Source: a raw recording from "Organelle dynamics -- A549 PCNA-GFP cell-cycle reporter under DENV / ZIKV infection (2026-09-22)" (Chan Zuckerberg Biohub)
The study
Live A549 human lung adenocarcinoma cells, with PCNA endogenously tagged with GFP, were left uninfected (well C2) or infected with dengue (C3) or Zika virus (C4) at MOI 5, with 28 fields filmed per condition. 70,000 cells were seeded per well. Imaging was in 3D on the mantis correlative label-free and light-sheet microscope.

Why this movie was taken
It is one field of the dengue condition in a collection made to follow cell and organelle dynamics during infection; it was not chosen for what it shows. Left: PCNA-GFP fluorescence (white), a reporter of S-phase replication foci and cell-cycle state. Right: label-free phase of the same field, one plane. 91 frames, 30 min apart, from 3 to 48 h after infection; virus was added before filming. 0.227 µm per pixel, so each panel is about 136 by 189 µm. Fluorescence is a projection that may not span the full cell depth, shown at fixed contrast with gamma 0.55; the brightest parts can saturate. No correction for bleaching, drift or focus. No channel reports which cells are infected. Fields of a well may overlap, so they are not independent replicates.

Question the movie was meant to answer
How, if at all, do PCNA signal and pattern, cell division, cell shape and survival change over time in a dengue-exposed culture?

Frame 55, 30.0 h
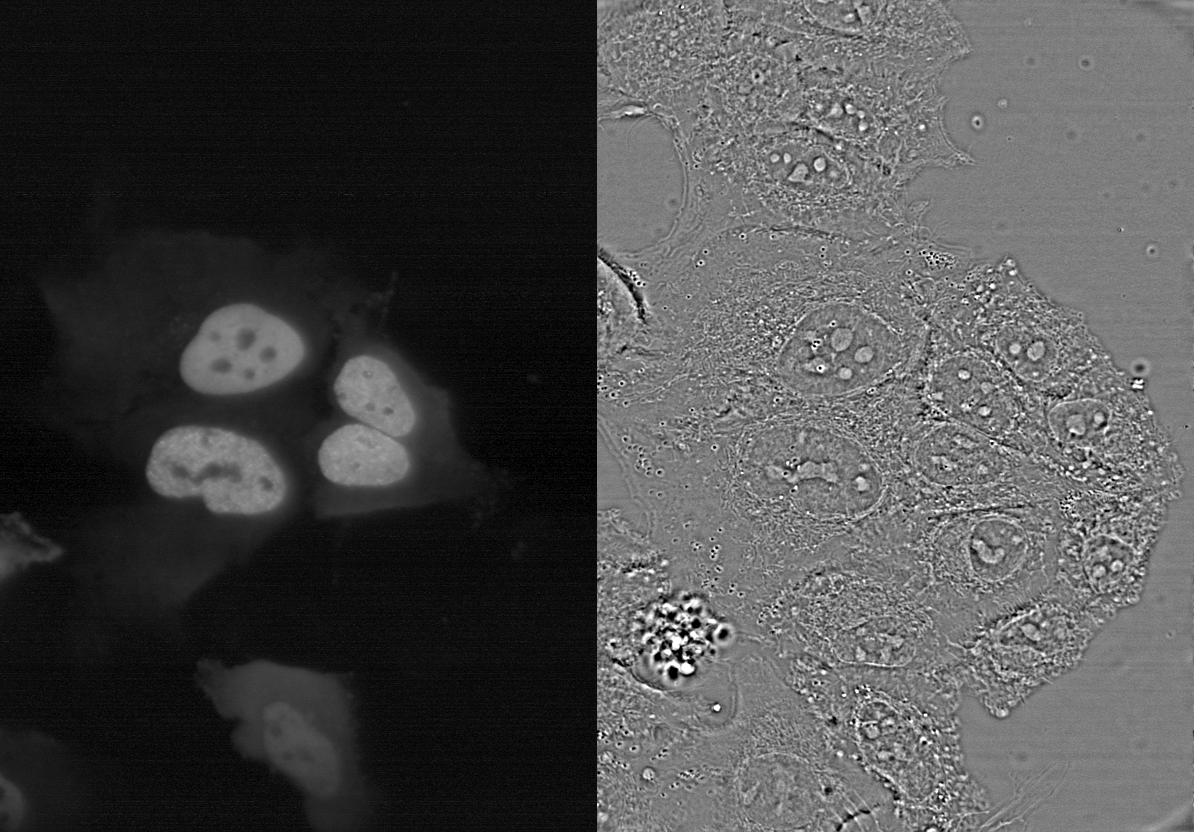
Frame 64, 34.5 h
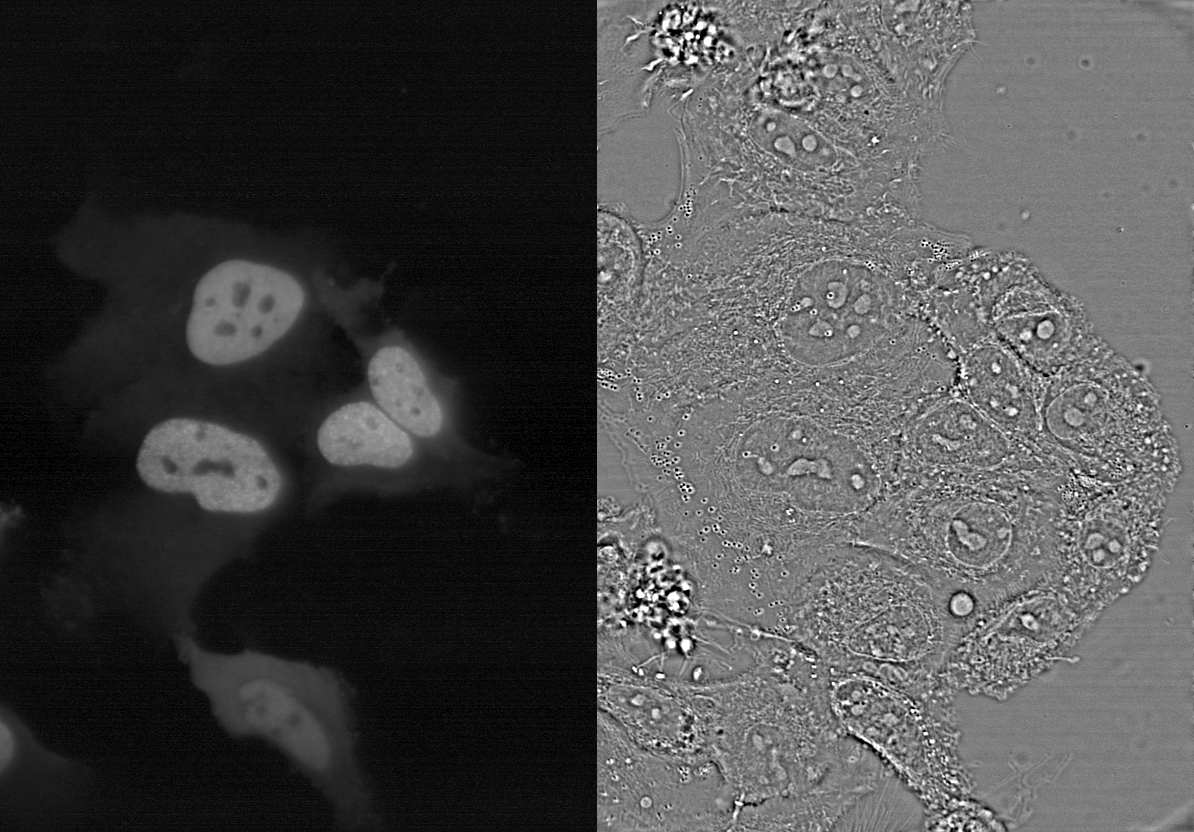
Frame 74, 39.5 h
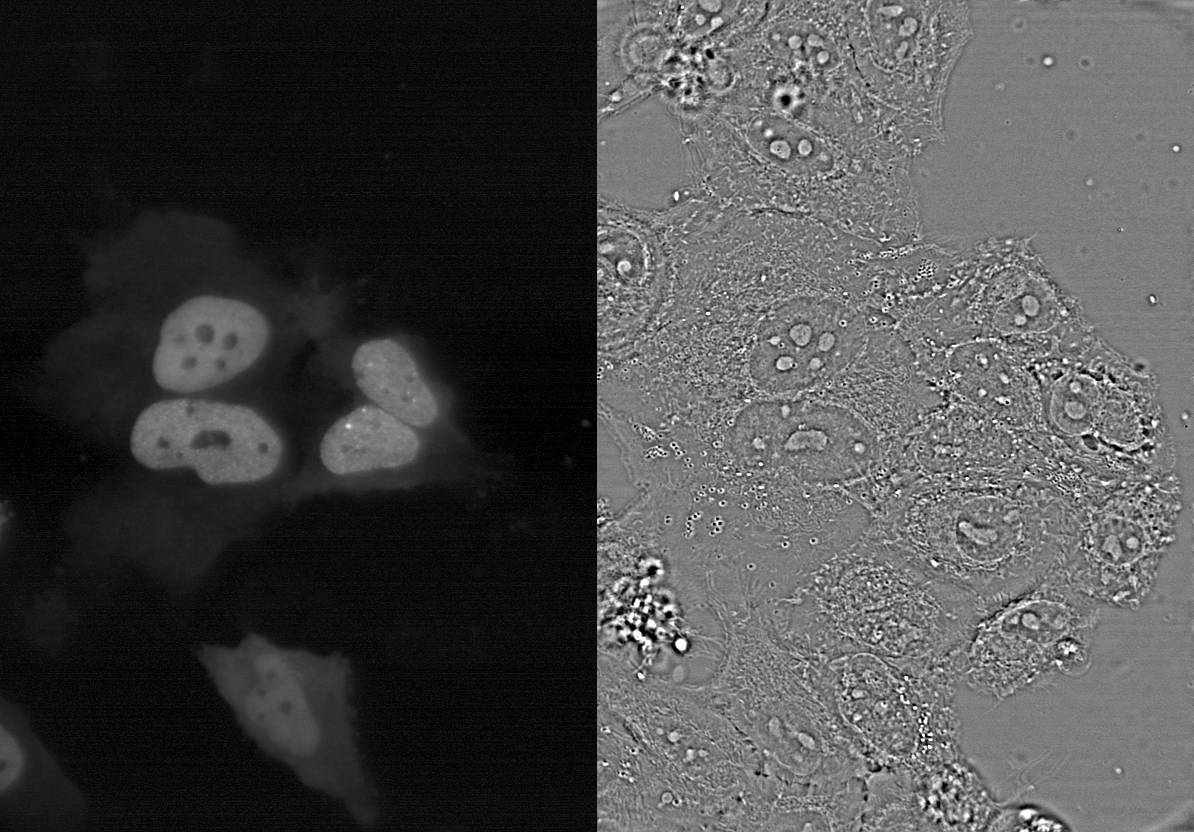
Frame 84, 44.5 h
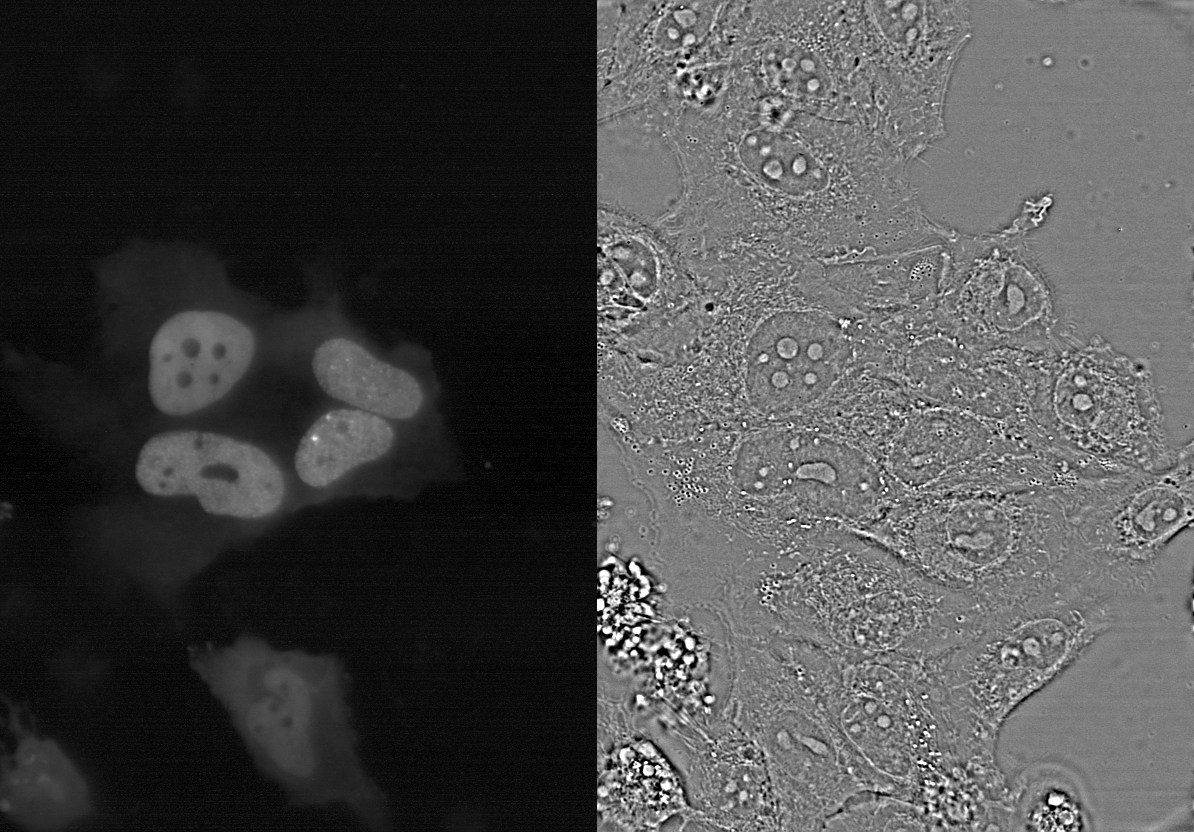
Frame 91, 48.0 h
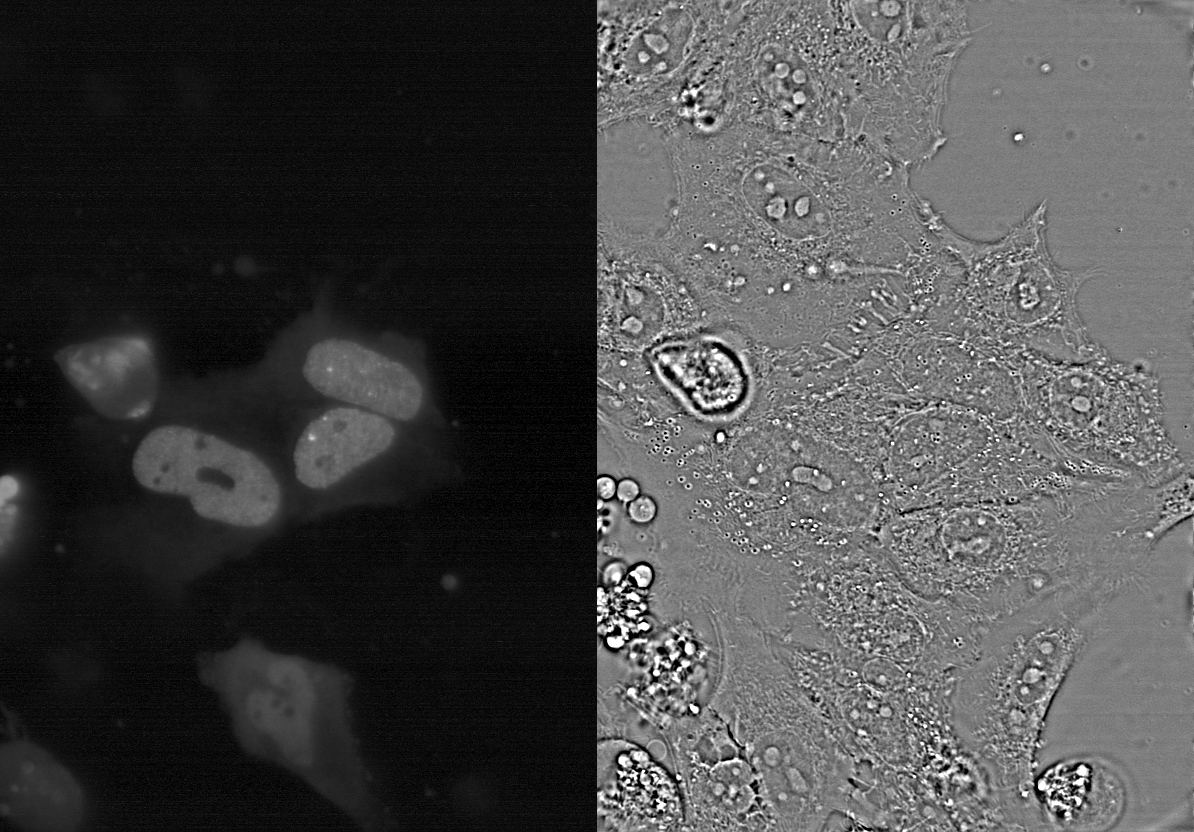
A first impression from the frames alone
Discrete PCNA spots appear about 17 h after S-phase exit and persist for hours. Frames: a small spot at 35.5 h becomes one dominant focus by 38.0 h and is still present at 48 h, while the oval nucleus gains weaker spots over a similar period. The spots emerge although overall signal declines, so bleaching cannot create them. Ordinary S-phase foci are numerous and turn over, whereas this is one long-lived site. Inference: persistent clamps at damaged or under-replicated heterochromatin, rDNA or telomeric sites, a repair body, or a PCNA aggregate. Appearance in both cells suggests a common trigger.

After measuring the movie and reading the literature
Late, lasting PCNA spots in two non-dividing nuclei
In one dengue-exposed field, two neighbouring nuclei finished copying their DNA, did not divide, and about 16 to 20 hours later each gained a small bright spot of the replication protein PCNA that stayed at the same place until filming ended; what the spots are is untested.

What the spots are cannot be tested here: there is no 3D stack, FRAP, damage stain, EdU or infection marker. What can be checked is whether they exist.

Two adjacent PCNA-GFP nuclei, among four post-S nuclei in this field, finish S phase by about 17-18 h. They do not divide in the remaining 30 h. Their projected area grows by 39-60% while total PCNA signal falls by 31-38%. Until about 31 h both are smooth apart from nucleolar gaps.

In the rounder nucleus a point appears at 33.5-34 h, slightly before the reported onset. It flickers at first, then strengthens to over four times the nuclear median by 40-43 h and remains almost four-fold at 48 h. Its absolute excess light also rises, from about 5 units at 35.5 h to over 17 at 41.5 h, so dimming of the surroundings cannot explain it. It keeps its place as the nucleus turns and swells. The oval neighbour gains a weaker, fluctuating spot from about 37.5 h. A dimming of all listed nuclei in this field at 36-37.5 h starts after the round spot does.

The projection could place an object lying on the nucleus inside it, or hide a site until the nucleus flattened. The first happens in an uninfected field, but that particle drifts away within frames. The second is not excluded, though total signal was steady when the spot emerged.

Against a general rule, about four of six dengue-well nuclei that stayed undivided for 16 h or more formed no spot, including two in this field. No track of eight or more detections appeared in three uninfected, one dengue and one Zika field, but short tracks of four to six did and were not inspected. Only about one uninfected nucleus was followed for nearly as long, and its post-S time is overestimated. The two positives may be sisters, so this may be one event. Neither exposure nor time after S is sufficient, and a dengue effect is unsupported.

The nearest work opened images endogenous PCNA and defines G2 by resolution of the last focus, about two hours before mitosis. What remains new is late birth and growth. This argues against a left-over clamp, although tracing the site back to S phase failed. Recruitment to a few chromatin sites is my preferred reading at 45%; a PCNA-GFP aggregate is the main rival. Zika caused no DNA breaks in A549 in one study, which weakens a viral-break trigger without testing dengue. No source paper exists, and ten title-and-abstract searches of open papers found no match.

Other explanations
(1) Non-chromatin PCNA-GFP body or aggregate (about 25%). FOR: one compact, growing, roughly 1 µm spot lasting over 14 h. AGAINST: it appears while PCNA falls. FRAP would decide.
(2) Abortive second S phase or limited re-replication (about 10%). FOR: enlarging nuclei and many weak dots late in the oval one. AGAINST: no full foci pattern within 14 h.
(3) A site that already existed but lay outside the projected depth, and entered it as the nucleus flattened or focus changed (about 7%). FOR: area rises and total signal falls; round-nucleus texture rises modestly, 0.050 at f62 to 0.065 at f80. AGAINST: total signal was steady at f62-66 when the spot emerged, and growth then continued for about 8 h.
(4) Object above or below the nucleus (about 5%). An uninfected field shows such a particle crossing nuclei, but it drifts off within frames. An attached object is not excluded.
(5) Retained late-S clamp (about 5%). AGAINST: about 13-15 h without a visible spot; not traced.
(6) Bleaching or illumination artefact (about 3%). Dimming at f67-70 hit all listed nuclei in this field, but the spot was visible at f62-66, and its absolute excess grew.
(7) Viral DNA breaks: a sub-case of the best reading. Zika did not induce breaks in A549 (PMC9606669); dengue was not tested in that experiment.

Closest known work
NEAREST: PMC3447815 (opened at passages): live endogenous PCNA in HeLa. G2 is scored at resolution of the last focus and lasts about 129 min; focus intensity generally declines; foci do not move. Same: immobile PCNA foci. What is left as new: foci first seen about 16-20 h after S exit that strengthen, in two nuclei.
PMC5464964 (opened at passages): endogenous mRuby-PCNA reporter; PCNA uniform in G1 and G2, falls on cell-cycle exit. Passages read do not describe late single foci.
PMC12316910 (opened at PCNA passages; abstract): G2 damage makes cells bypass mitosis into tetraploid G1. A possible state of these cells; no PCNA foci in the passages read.
PMC9606669 (opened at passages): Zika does not induce breaks in A549; cites dengue altering DNA-PK. No PCNA in the passages read.
PMC4956615 (abstract only): Elg1 loss retains PCNA on yeast DNA into G2/M; retention, not late gain.
PMC7229844 (abstract only): ATAD5 loss and PCNA retention.

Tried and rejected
Two pair segmentations crashed on a wrong seed; fixed in a check. Registration-based tracing of the sites back to S phase failed at its first step (about 17 px off) and is not used. A first nucleus-based spot scan missed or rarely kept the known pair and gave a false hit on a drifting particle in an uninfected field; its other candidates were not followed up. It was replaced by the track detector, which skips dim and strongly textured nuclei and was tuned after seeing the main spots, so it is not a blind test. Automatic post-S times are approximate: some tracks jump or cross mitosis, one bilobed nucleus is split in two, and one uninfected nucleus called 20 h post-S still shows foci later, so its true time is shorter.

